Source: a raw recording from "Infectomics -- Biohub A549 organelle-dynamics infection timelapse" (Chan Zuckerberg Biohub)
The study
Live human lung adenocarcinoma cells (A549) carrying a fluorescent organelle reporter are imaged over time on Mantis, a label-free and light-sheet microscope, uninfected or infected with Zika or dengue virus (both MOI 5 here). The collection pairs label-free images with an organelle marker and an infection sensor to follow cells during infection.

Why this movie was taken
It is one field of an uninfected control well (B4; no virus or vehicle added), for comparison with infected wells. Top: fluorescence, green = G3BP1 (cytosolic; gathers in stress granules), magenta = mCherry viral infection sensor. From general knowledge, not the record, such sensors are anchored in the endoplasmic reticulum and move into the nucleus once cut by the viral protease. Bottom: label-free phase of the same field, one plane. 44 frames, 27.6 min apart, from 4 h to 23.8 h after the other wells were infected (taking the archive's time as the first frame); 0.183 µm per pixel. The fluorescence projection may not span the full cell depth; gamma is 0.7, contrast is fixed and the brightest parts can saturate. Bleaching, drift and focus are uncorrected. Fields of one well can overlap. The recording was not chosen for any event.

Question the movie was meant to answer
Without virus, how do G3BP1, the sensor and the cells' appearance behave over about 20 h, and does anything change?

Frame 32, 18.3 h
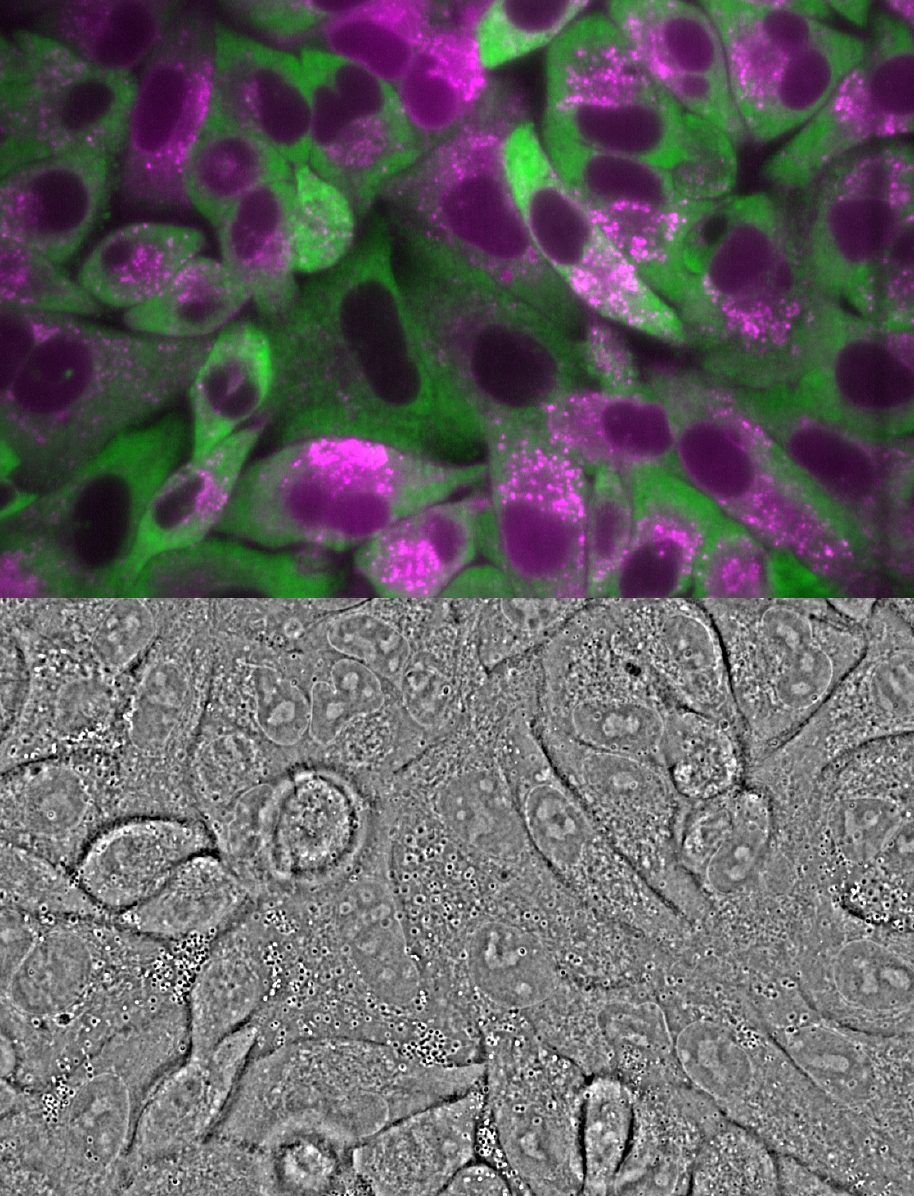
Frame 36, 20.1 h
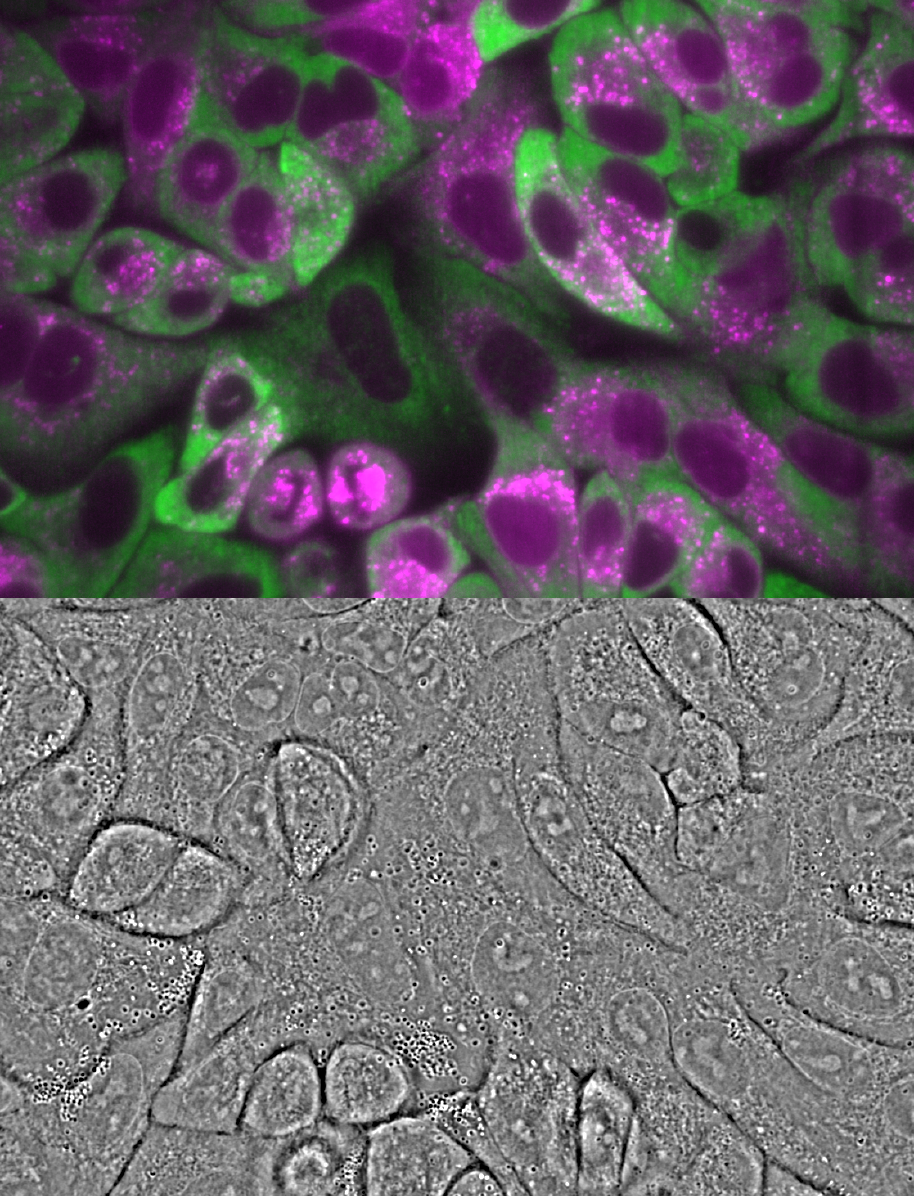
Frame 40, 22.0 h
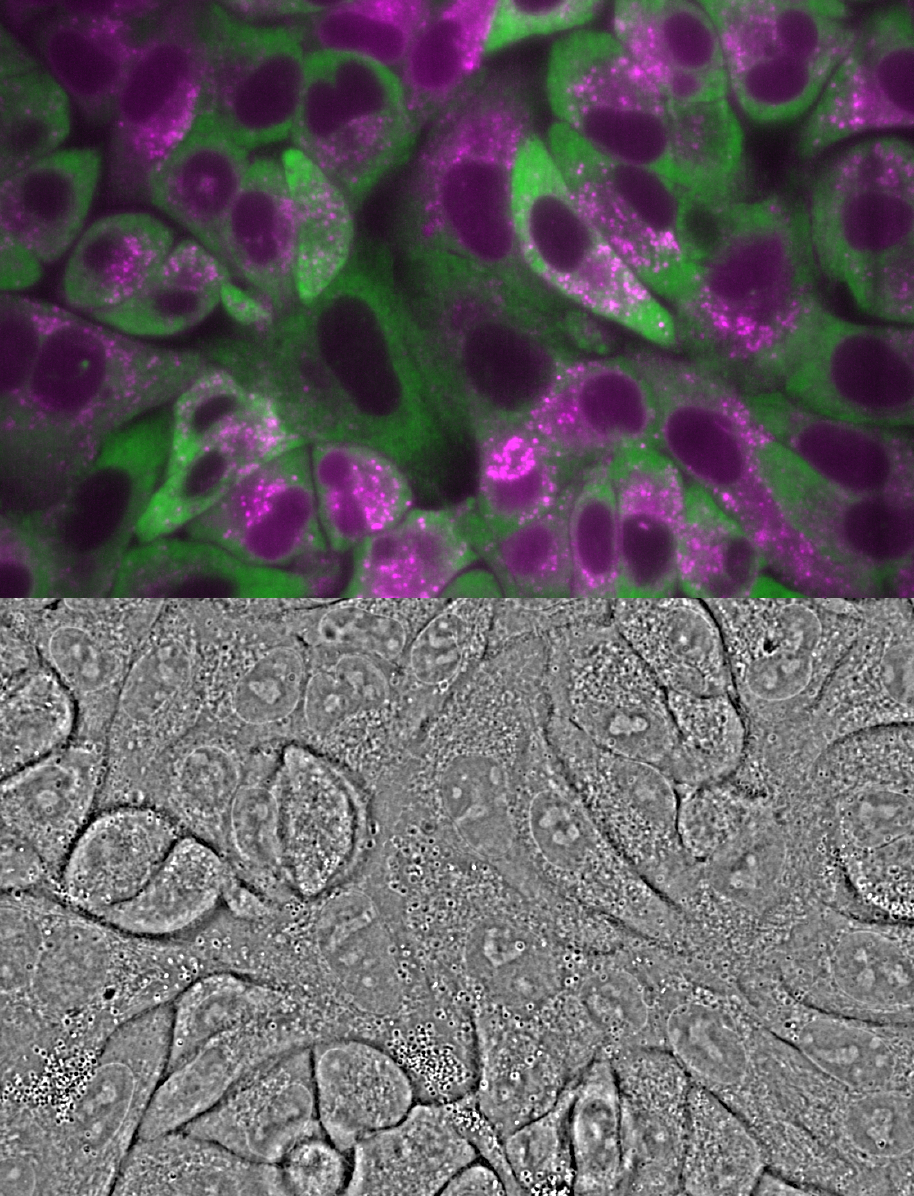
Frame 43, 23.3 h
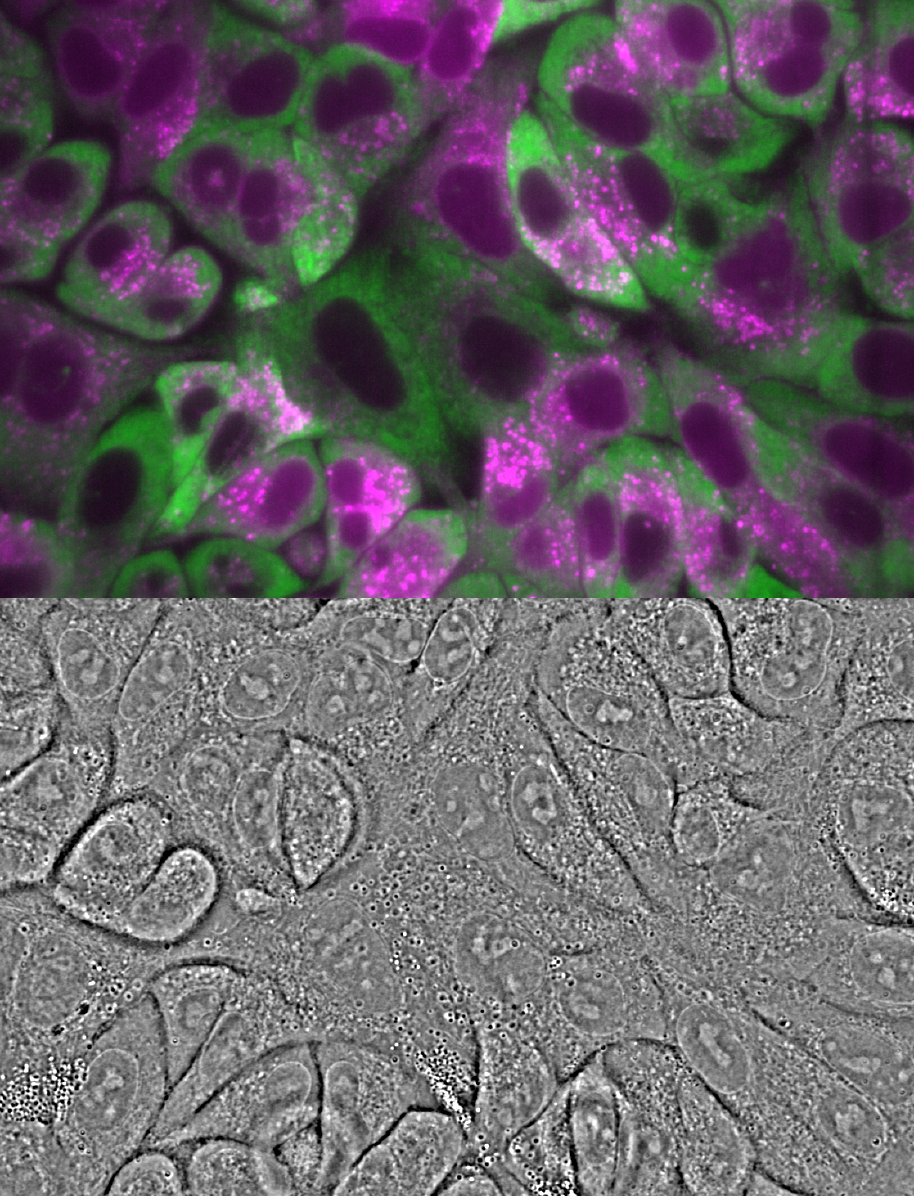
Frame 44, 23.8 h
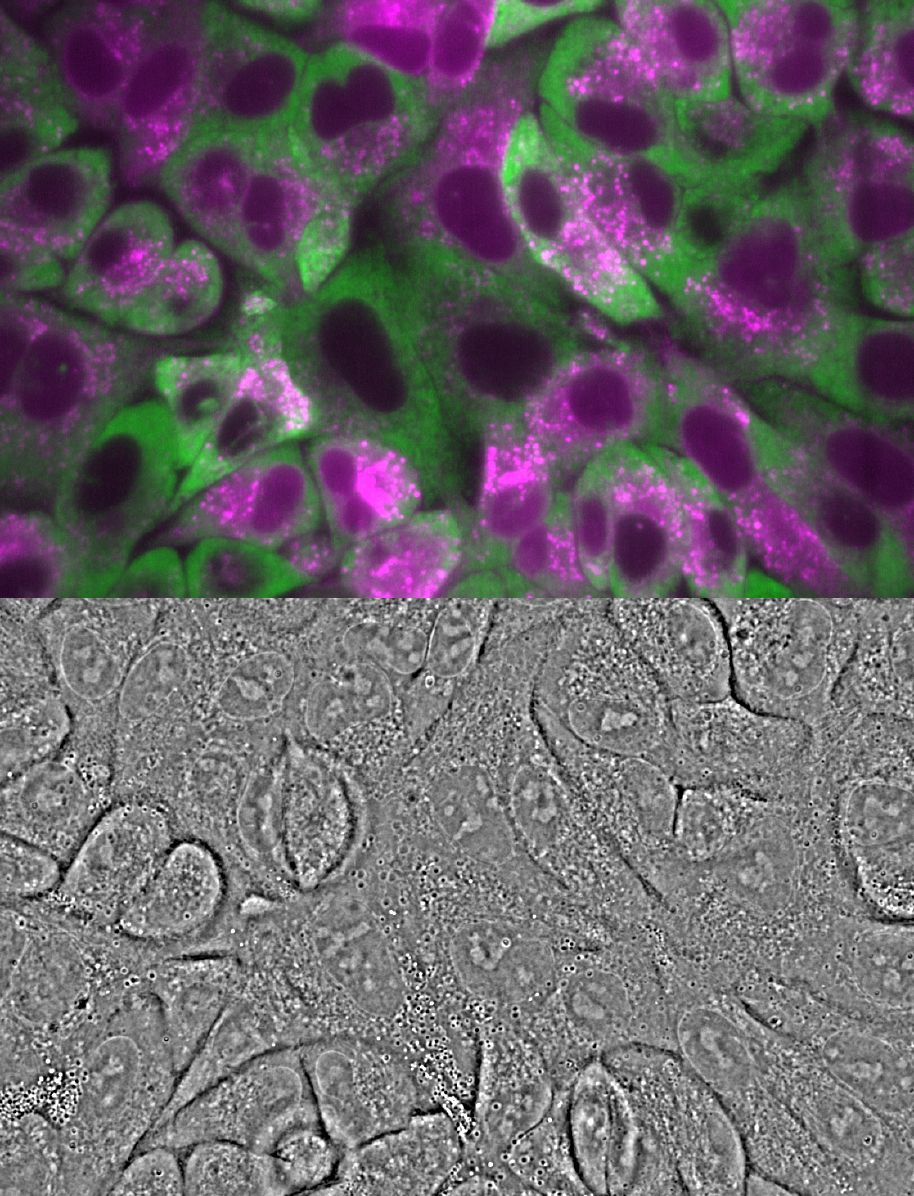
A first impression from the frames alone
Sensor mass occupies a nuclear cleft that deepens after division. Seen: at 20.1 h massed puncta sit against dark bands, probably chromosomes; the nucleus then re-forms bilobed around that mass, and the cleft deepens to 23.3 h while puncta stay in it. Another daughter's cleft closed within a few hours. Inference: a bulky cluster of lysosome-like compartments may obstruct chromosome gathering or indent the new nucleus. Chromosome missegregation or centrosomal forces acting on both nucleus and organelles could produce the same picture.

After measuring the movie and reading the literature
Cleft nuclei after division, without needing organelle clumps
After one uninfected lung cancer cell divided, bright organelles sat against a daughter nucleus that stayed two-lobed for at least 3.2 hours, but lasting clefts were seen in 1 of 5 puncta-rich and 2 of 5 puncta-poor newborn cells, so the organelle clump is not shown to be the cause.

The tests that could decide cause cannot be run here: there is no DNA, lamin, centrosome or lysosome marker, no full-depth stack and no perturbation. The statistical tests that could be run were inconclusive.

Seen: an uninfected cell with a large cap of sensor-bright puncta divides and splits it unequally. At frame 36 puncta lie on both faces of each daughter's dark chromatin band. From frame 37 the right nucleus is a dumbbell with puncta at its waist, still two-lobed at frame 44, 3.2 h later; the left becomes nearly smooth. The shape shows in green, independent of red saturation.

Deepening is not established. The neck/lobe ratio falls mainly in the last two frames, the trend is threshold-dependent and not significant, and neck width has no significant trend. Field-wide sharpness drops at frames 38-40 and recovers by 43-44, so both the late narrowing and the dip and return of bright puncta may be optical. The projection may also overlap two lobes. It is unlikely to create a two-lobed shape over eight frames.

Obstruction by the puncta is not supported as a cause. Among 10 hand-chosen daughters of 7 divisions, lasting clefts occurred in 1 of 5 puncta-rich and 2 of 5 puncta-poor cells (Fisher p = 1.0). In another field of the well a puncta-poor daughter stays heart-shaped for about 11 h while its puncta-rich sister is mostly bean-shaped or ovoid. In the main movie a daughter with few bright puncta has a slit up to about 5 um deep. In sensor-free B1 one measured daughter is two-lobed only briefly, frames 24-26.

Against my reading: correlations of puncta with neck ratio lean the proposed way, across daughters (rho -0.29, p 0.42) and within the target (-0.40 to -0.52, p 0.18-0.32). Three puncta-poor daughters had no lasting cleft. Puncta lay in the slit cell's hollow at frame 8, and sensor signal stayed in the slit. The puncta-rich sister in other5 had an early cleft and later a hollow facing puncta. The heart shape weakens at the loosest threshold. So puncta are neither necessary nor sufficient in these ten cells, but an influence on this one is not excluded.

The best reading, inferred, is ordinary variation in post-mitotic nuclear shape, with pole-associated organelles lying in the hollow. My impression that the mother was already two-lobed was not borne out.

The nearest opened paper reports lobulation arising at mitotic exit after YB-1 loss; vimentin at concavities and toroidal nuclei are related. What remains new is one cell's description.

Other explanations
1. The puncta mass obstructs gathering or indents this nucleus: about 15%, not excluded for this cell. For: both faces packed at 36, waist contact, target sister contrast, the non-significant correlations. Against: the reversed sister contrast in other5, D1's slit with few puncta, 4 of 5 puncta-rich daughters without a lasting cleft.
2. Chromosomal or lamina cause (missegregation, large genome): about 10%. No lagging chromatin resolved at 27.6 min. The mother's nucleus looked two-lobed by eye, but measured neck ratio was 0.84-1.00 in 9 frames with leaky outlines, so inheritance of a two-lobed shape is not supported by measurement.
3. Cytoskeletal indentation (vimentin, microtubules): about 5% as a separate cause; not testable here.
4. Projection, focus or rotation: about 5% for the whole picture, but likely for much of the late 'deepening' (sharpness rises at 43-44).
Puncta being lysosome-like is inference from appearance.

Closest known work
Nearest opened: PMC4350100 (passages): YB-1 knockdown in HeLa gives lobulated nuclei at G1 through defective envelope re-formation by mislocalised microtubules, reduced by low nocodazole. Same: lobulation arising at mitotic exit. Differs: knockdown, no organelle mass. Left as new: only the description of puncta on both chromatin faces and at the waist in one unperturbed daughter.
PMC11647624 (opened, passages): vimentin accumulates at nuclear concavities in MDA-MB-231 and depletion restores shape. Same: material sitting in nuclear concavities. Differs: filaments, no post-mitotic timing in the passages read.
PMC10822581 (opened, passages): toroidal nuclei with a void holding cytosolic components, in 80% of screened cell lines. Differs: rings. It cites Almacellas 2021 (PMC8032240, tried, not in the open collection).
PMC8414588 (opened, passages): review; lysosomal dysfunction may lead to toroidal nuclei. Differs: function, not bulk.
PMC9066052 (abstract only): endomembranes ensheath misaligned chromosomes. PMC6957743 (abstract only): chromatin-proximal lysosomes leak in prometaphase and aid segregation. Neither describes a daughter cleft in what was read.

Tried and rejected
My earlier argument that the cleft outlasted a real fall in puncta: withdrawn, the dip follows field-wide focus. My earlier claim that the mother was already two-lobed: not supported by measurement. My claim that lobes swell round a constant waist: reduced, since focus changes too and area fell from 37 to 38.
Whole-field segmentation merged nuclei with dark gaps; first polygons leaked at 41-42; redone. D2 was left out (outlines leaked at 17, 18, 20; neighbouring puncta counted); D4 at 20 and 23 and D11 at 44 left out for the same reason; E1 rests on 2 frames. B1's second daughter has broken outlines at 23-24 and no reliable neck (0.91-1.00), so its notch is by eye only. Crops in checks missed the intended other5 and other8 divisions and were re-aimed. Not run: perturbation, full-depth stacks, organelle, DNA or lamin markers (not available).

